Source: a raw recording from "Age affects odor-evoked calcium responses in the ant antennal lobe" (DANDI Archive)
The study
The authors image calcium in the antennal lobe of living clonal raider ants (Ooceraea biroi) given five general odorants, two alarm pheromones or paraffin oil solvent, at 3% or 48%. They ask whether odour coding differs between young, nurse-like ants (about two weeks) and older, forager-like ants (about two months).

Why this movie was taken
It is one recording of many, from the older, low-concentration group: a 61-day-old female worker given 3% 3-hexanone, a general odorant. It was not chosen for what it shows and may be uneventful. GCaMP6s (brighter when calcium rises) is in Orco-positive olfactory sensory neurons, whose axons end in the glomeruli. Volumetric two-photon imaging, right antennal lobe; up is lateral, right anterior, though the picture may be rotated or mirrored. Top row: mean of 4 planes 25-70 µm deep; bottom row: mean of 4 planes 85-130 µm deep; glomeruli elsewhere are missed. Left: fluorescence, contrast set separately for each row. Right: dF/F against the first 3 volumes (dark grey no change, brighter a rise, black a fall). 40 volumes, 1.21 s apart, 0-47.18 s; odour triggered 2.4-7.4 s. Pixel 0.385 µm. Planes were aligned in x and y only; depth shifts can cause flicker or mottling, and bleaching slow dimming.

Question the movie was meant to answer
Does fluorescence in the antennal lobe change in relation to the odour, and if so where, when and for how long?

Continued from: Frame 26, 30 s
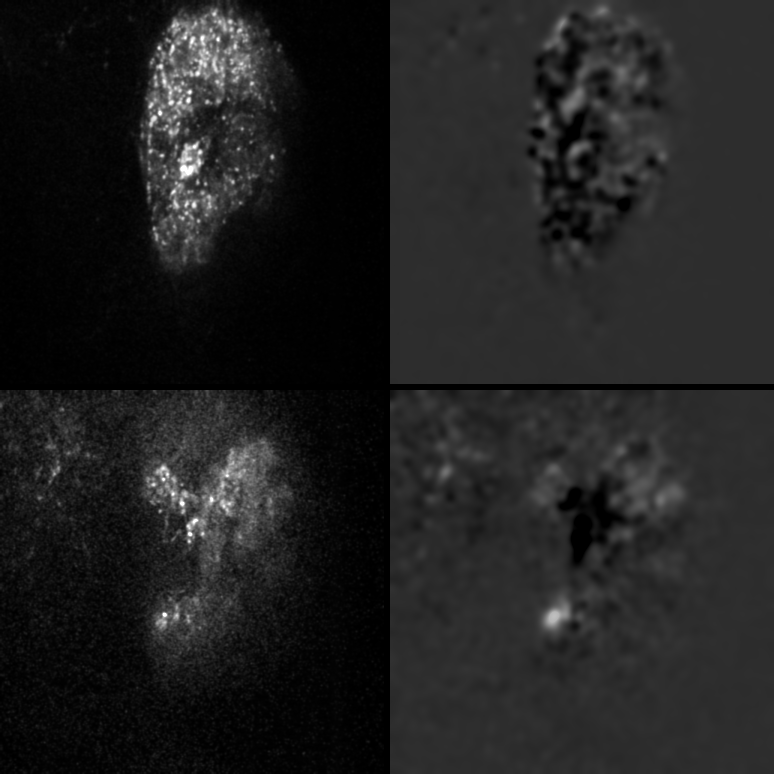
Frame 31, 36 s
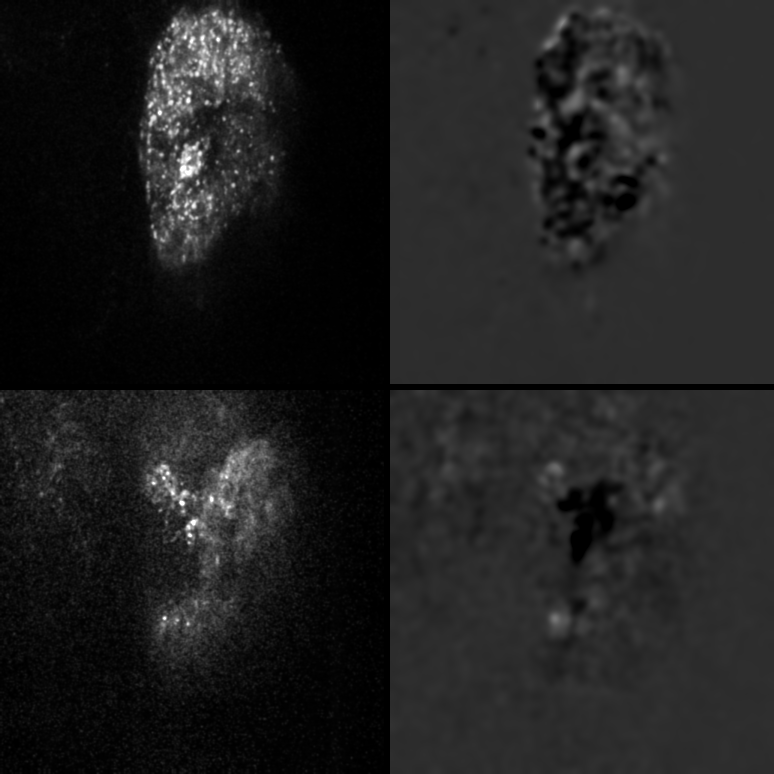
The sensory axons of the deep oval have lost most of their calcium rise about 29 s after the odour trigger ended. Their signal is near 20% at 31-33 s and about 12% at 36 s, only just above the patchiness around it. This fits the remaining calcium being cleared along one slow decline, although the nearby fork arm dims with it, so some of the late loss may be movement.

The spot in the deep axon group beyond the fork stays bright until 33 s, then fades over two to three volumes. Its puncta remain recognisable but weaker, so a continuing one-way drift would not explain it. A partial return in depth is likely, because the axons elsewhere dim together; a spontaneous calcium rise ending remains possible.

The fork junction stays dark, probably from lasting displacement from the baseline position, since the darkening follows its puncta. The superficial axons show only shifting mottling, with the marginal dark patch larger at 35-36 s and no glomerular response.

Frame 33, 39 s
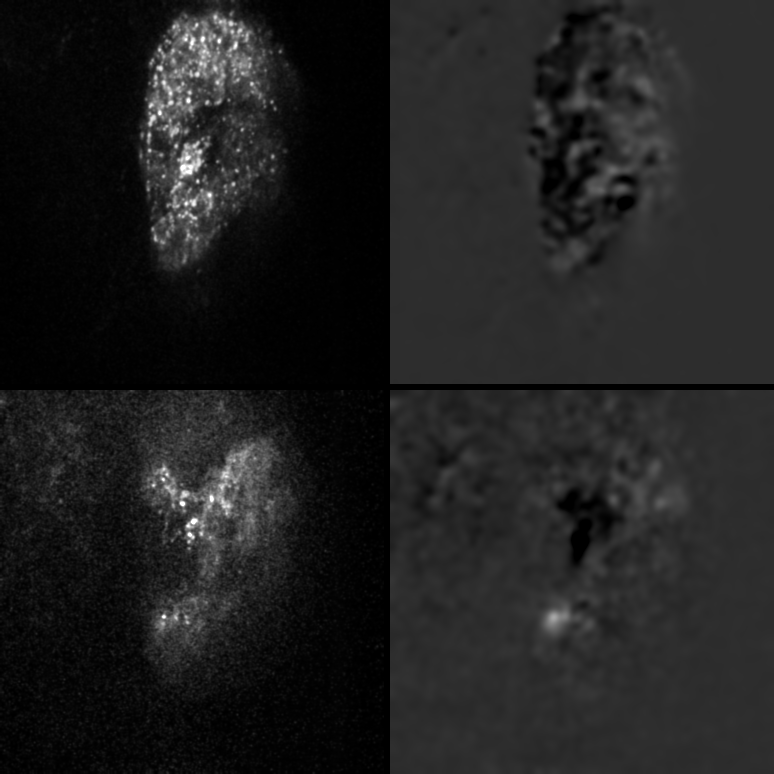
The sensory axons of the deep oval stay near baseline about 32 s after the odour trigger ended. Only a faint patch remains at 38 s, and its slight brightening at 39 s comes with similar mottling in the nearby fork arm, so this looks like movement rather than renewed odour input.

The spot in the deep axon group beyond the fork brightens again at 38 s and further at 39 s, around the same few puncta. At 39 s the fork also changes: its junction loses some of its darkening, and the bright patch at the tip of the puncta-rich arm disappears. Another depth shift fits that last step, but the spot had already begun to recover at 38 s while the junction was still fully dark. Spontaneous firing in those axons, perhaps in repeated bouts, therefore remains a real alternative.

In the superficial axons, part of the margin turns from bright to dark while the opposite side brightens mildly, again favouring displacement, with no glomerular response.

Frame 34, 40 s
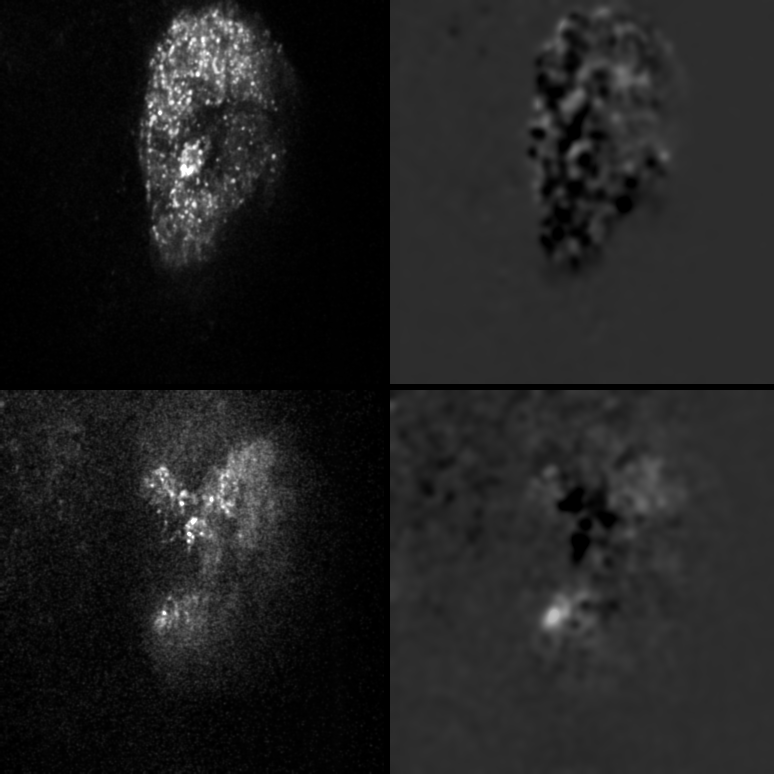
The sensory axons of the deep oval show no renewed odour response about 33 s after the trigger ended. Its faint patch loses its outline, and a broader, diffuse brightening spreads over the end of the nearby fork arm instead. A returning response should refill the original glomerulus, so another depth shift is the likelier cause.

The spot in the deep axon group beyond the fork brightens for a third volume, with its peak on one punctum and a haze around it. Its steady climb while the fork's puncta rearrange and the junction's dark area breaks into separate spots keeps spontaneous firing possible. However, those changes also show that the depth moved again, and the spot's neighbouring puncta look different, so this volume cannot decide between them.

In the superficial axons, mild brightening at the narrow end of the neuropil turns into small dark spots as puncta blur or shift. Such scattered, punctum-sized losses favour displacement over inhibition, and no glomerulus responds there.

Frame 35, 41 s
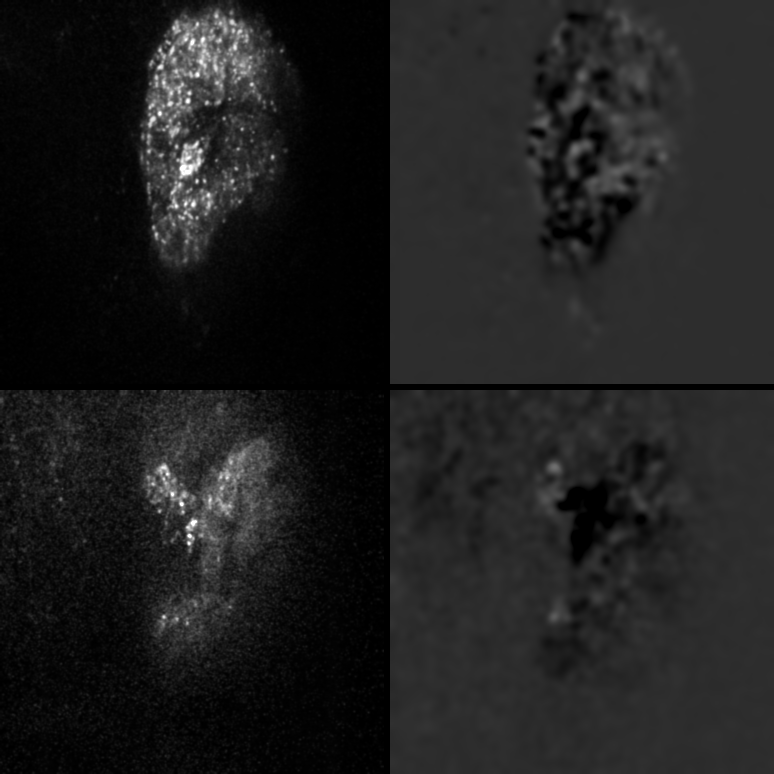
The deep axons beyond the fork lose most of their bright spot within one volume, and displacement explains this better than the end of a firing bout. GCaMP6s usually dims over a second or more, and from a strong rise a near-complete fall in 1.2 s would be fast. The puncta there also change, from one dominant punctum in a haze to a row of smaller ones, and the tissue just beyond darkens. This weakens the case for repeated spontaneous firing that I made at 39 s, although a calcium rise could have moved out of the sampled planes.

The rest of the lobe shifts too: the junction's dark spots merge, puncta sharpen in the puncta-rich arm, and the other arm's diffuse brightening breaks into dark and light patches. That loss supports movement there, and the oval's sensory axons show no renewed response. Superficially, a faint strand appears beyond the narrow end as the mottling rearranges, with no glomerular rise.

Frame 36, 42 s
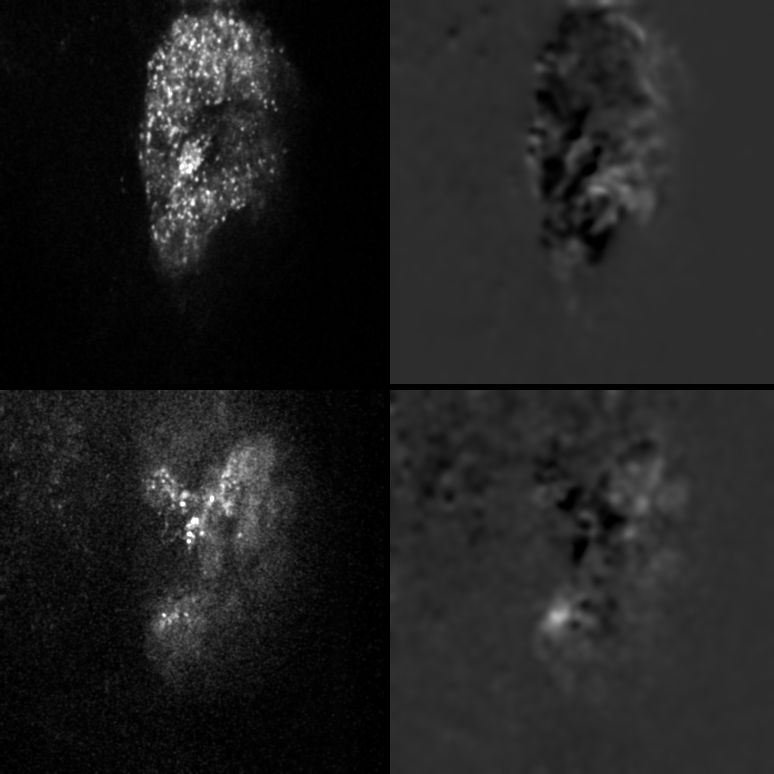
The brain has probably moved back toward its depth at 40 s, carrying the deep axons beyond the fork into the sampled planes again. Their spot regains its bright peak and haze within one volume. At the same time the junction's dark area again splits into separate spots, the tip of the puncta-rich arm loses its bright patch, and diffuse brightening returns over the end of the other arm. GCaMP6s can rise this fast, so the recovery alone would not rule out firing, but a fall and return in step with the whole fork supports the displacement I favoured at 41 s. Raised calcium seen only when those axons are in view remains possible.

Faint rounded brightening along the lobe's outer edge, beside that arm, appears with the same shift, so it is weak evidence for renewed glomerular input about 35 s after the trigger ended. The superficial axons show streaky mottling and a thin bright edge, and the strand beyond their narrow end fades, again fitting movement.

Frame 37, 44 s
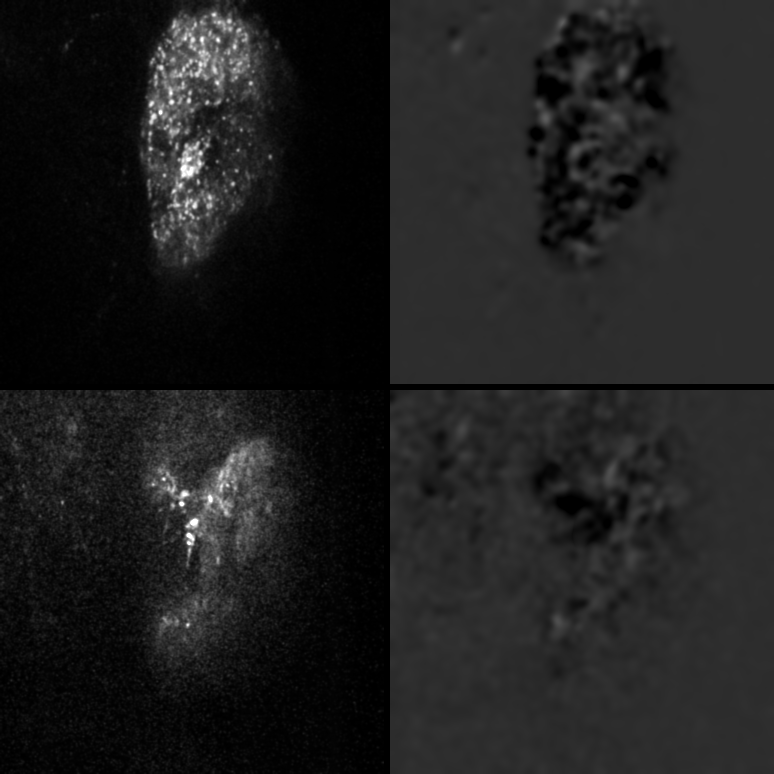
The brain has probably shifted in depth again, taking the deep axons beyond the fork largely out of the sampled planes. Their spot loses its bright peak and most of its haze within one volume, leaving a few weak puncta. As at 41 s, the junction's dark spots merge and the other arm's diffuse brightening breaks into mottling. A second fast loss in step with the fork strengthens the case for displacement over firing bouts, although the puncta-rich arm is now dimmer, so the position is not simply the same one.

The rounded brightening along the lobe's outer edge disappears too, which argues against renewed glomerular input about 36 s after the trigger ended; the oval's sensory axons stay near baseline. In the superficial axons, bright streaks near the margin give way to punctum-sized dark spots scattered across the neuropil. Inhibition should dim whole glomeruli smoothly, so puncta leaving their baseline positions is likelier.

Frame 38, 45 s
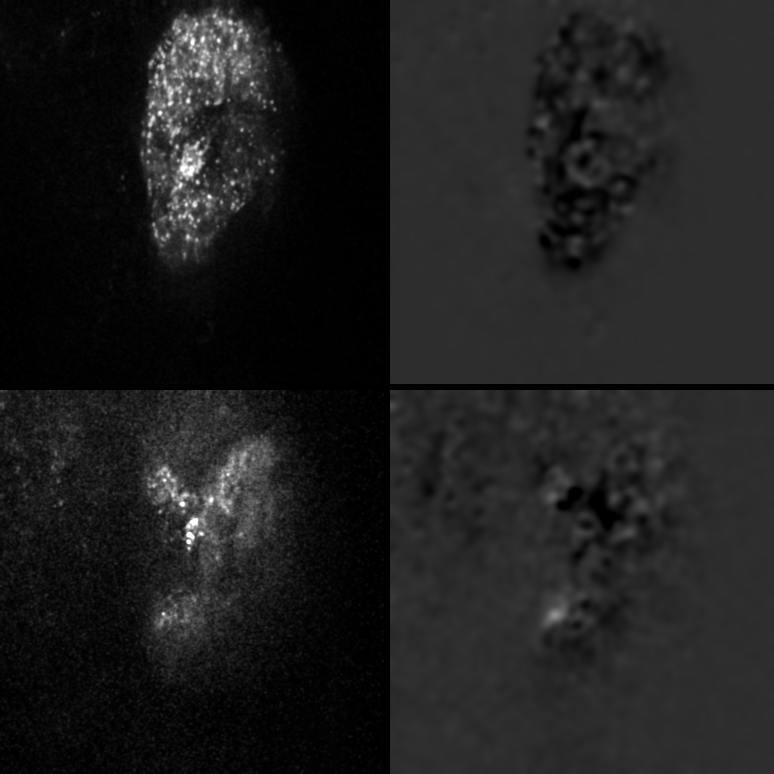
The brain has probably shifted in depth once more, bringing the deep axons beyond the fork back into the sampled planes. Their spot brightens within one volume around one dominant punctum, with small dark partners beside it, while puncta reappear in the puncta-rich arm and the junction's dark area splits into separate pieces. This second return in step with the fork again favours displacement over firing bouts. The match with 42 s is incomplete, however: the puncta-rich arm now brightens mildly near its tip, where it had lost signal then. The brain therefore does not simply revisit one position, and some calcium rise in the spot's axons cannot be excluded.

The oval's sensory axons show no renewed response about 37 s after the odour trigger ended. Superficially, the dark spots weaken across the broad end of the neuropil but persist toward the narrow end. Such rapid, uneven recovery fits puncta moving back toward their baseline positions better than inhibition lifting, and no glomerulus-sized rise appears.

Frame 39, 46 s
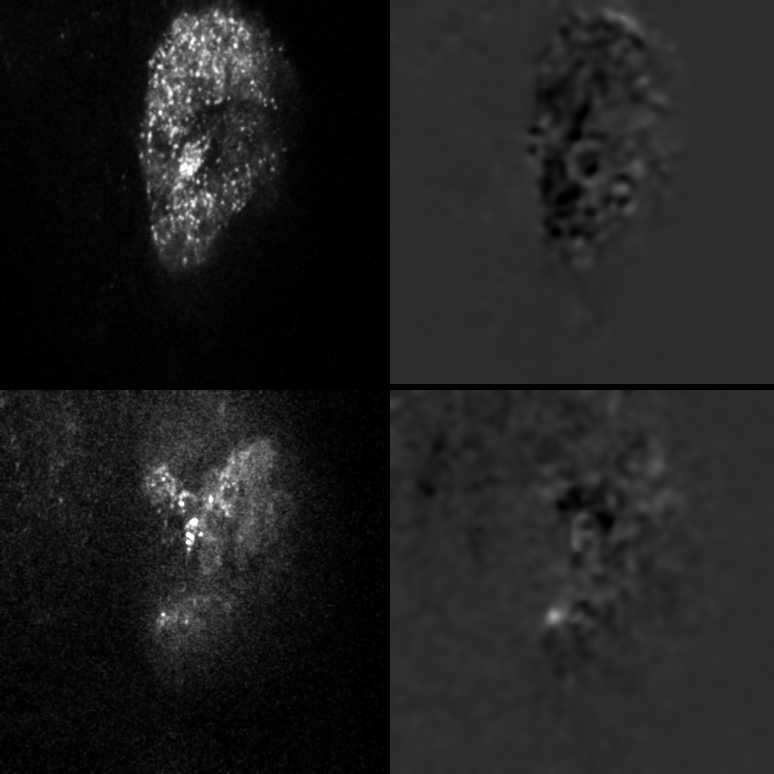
The brain has probably shifted in depth again, but this time the deep axons beyond the fork stay in view. Their spot remains bright and narrows to one dominant punctum as the haze around it fades, while the junction's dark area weakens and the puncta-rich arm loses its mild brightening. The spot therefore does not follow the fork at every step, so the lockstep I relied on at 44-45 s is looser than I implied. A gain confined to one punctum still suits refocusing better than firing across a glomerulus's terminals.

Faint rounded brightening returns along the lobe's outer edge, as at 42 s, while the end of the nearby arm looks smoother and fuller. Its arrival with this rearrangement, about 39 s after the odour trigger ended, favours movement over renewed input to the oval's sensory axons.

In the superficial axons, the narrow tip turns from dark to mildly bright, a bright rim forms at the broad end and one margin darkens. Such opposed edges fit tilt or displacement, with no glomerular response.

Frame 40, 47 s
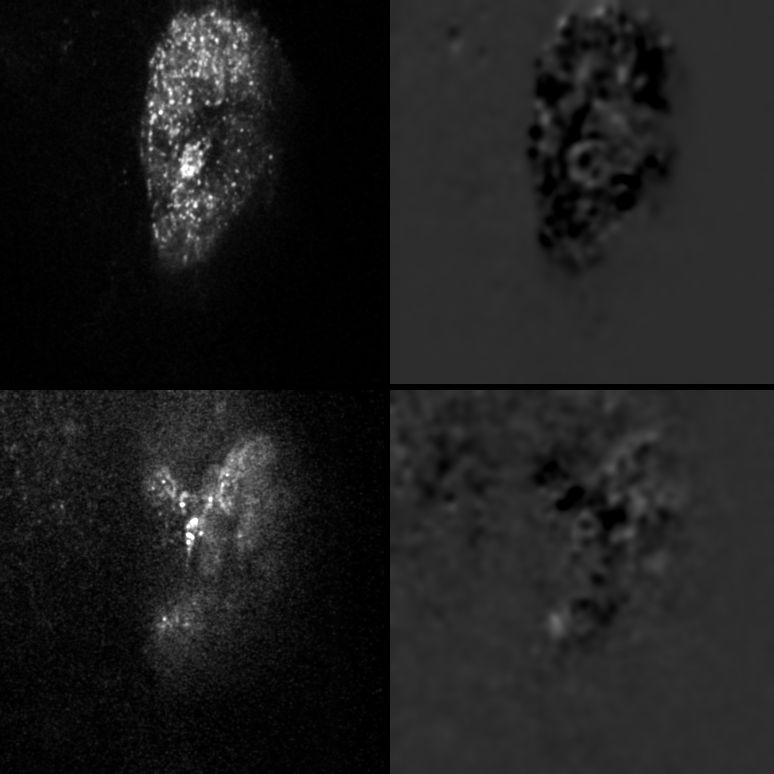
The brain has probably shifted in depth again, moving many superficial axons away from their baseline positions. Along the margin that was mildly bright at 46 s, puncta vanish from raw fluorescence and punctum-sized dark spots replace them, while the narrow tip loses its brightening. Inhibition would not be expected to remove scattered puncta this abruptly.

The deep axons beyond the fork move with it: their dominant punctum weakens, and the puncta-rich arm darkens. This third fast loss again favours displacement, though spontaneous firing cannot be fully excluded. The brightening along the lobe's outer edge becomes patchy, and the oval's sensory axons show no renewed response.

Over the whole trial, one deep glomerulus received 3-hexanone input: calcium began to rise by about 4 s, peaked near 80% in dF/F at 7 s, held about 55-65% to 13 s, halved by about 25-27 s and was near baseline from about 36 s. A second, weaker glomerulus probably responded too. Another 3% 3-hexanone trial in this ant activates both patches with the same spacing, and a 3% isopropanol trial raises neither, so airflow alone is an unlikely cause; no solvent trial was examined.

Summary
Olfactory sensory neurons carry odour signals from the antenna to the antennal lobe, where axons sharing a receptor generally converge on one glomerulus. Their spikes admit calcium into the terminals, so GCaMP6s reports the lobe's sensory input, not its output. By 4 s, about 1.2 s after the trigger, calcium had probably begun to rise in one deep, oval glomerulus near the lobe's outer edge, and at 5 s the response was clear. It peaked near 80% in dF/F at 7 s, as the odour ended, held about 55-65% from 8 to 13 s, then declined slowly: about half that level by 25-27 s, 25% at 30 s and about 10% at 36 s. Slow decay of receptor firing, lingering vapour or slow calcium clearance could sustain this tail. A weaker neighbouring glomerulus probably responded as well. The superficial axons showed only shifting mottling, and the deep fork and the axons beyond it changed repeatedly, mostly as the brain moved in depth.

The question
Largely answered. Fluorescence changes in relation to the odour in the sensory axons of the deep oval: a faint rise at 4 s, a clear one at 5 s, a peak at 7 s, and a slow fade until about 36 s. At 8 s the oval is plain in both dF/F and raw fluorescence while the axons around the fork are dark; at 24 s about half the plateau remains, and at 41 and 47 s it has gone. Its fixed place and smooth outline favour calcium over movement. A second 3% 3-hexanone trial in the same ant activates the same oval with the same early onset, and a 3% isopropanol trial does not raise it, so odour is likelier than airflow, although no solvent trial was examined. Superficial axons show no clear response, but movement and the unsampled depths could hide weak ones. One age group cannot show an age effect.

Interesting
1. Calcium in the oval outlasts the odour by more than 20 s, longer than GCaMP6s decay usually allows. In flies, most sensory axon responses return to baseline within a 20 s recording (PMC5960692). Two other ants of this age given 3% 3-hexanone also keep one deep glomerulus raised at 30 s, so the tail is not peculiar to this animal. Its receptor neurons may keep firing, or ketone may linger in the air or antenna. I am confident of the long tail, not of its cause. Measuring vapour at the antenna while recording spikes from its sensilla would help.

2. A faint, rounded patch beside the oval flickers with depth shifts, yet stays a little brighter than the tissue around it from 5 s to about 27 s. It is probably a second receptor class weakly sensitive to 3-hexanone. Confidence is moderate: the second 3-hexanone trial in this ant shows the same patch, brighter and at the same distance from the oval, and the isopropanol trial does not. Trials at 48% in this ant, with depth-corrected imaging, should make it grow with dose.

3. Axons beyond the fork brighten from 18 s, last to 33 s, then flicker from 38 s. Displacement is likelier, since their puncta change and their ups and downs follow the rest of the deep axons, almost step for step after 39 s, but spontaneous firing is possible. A calcium-insensitive reporter imaged alongside GCaMP6s, plus recordings without odour, would distinguish them.

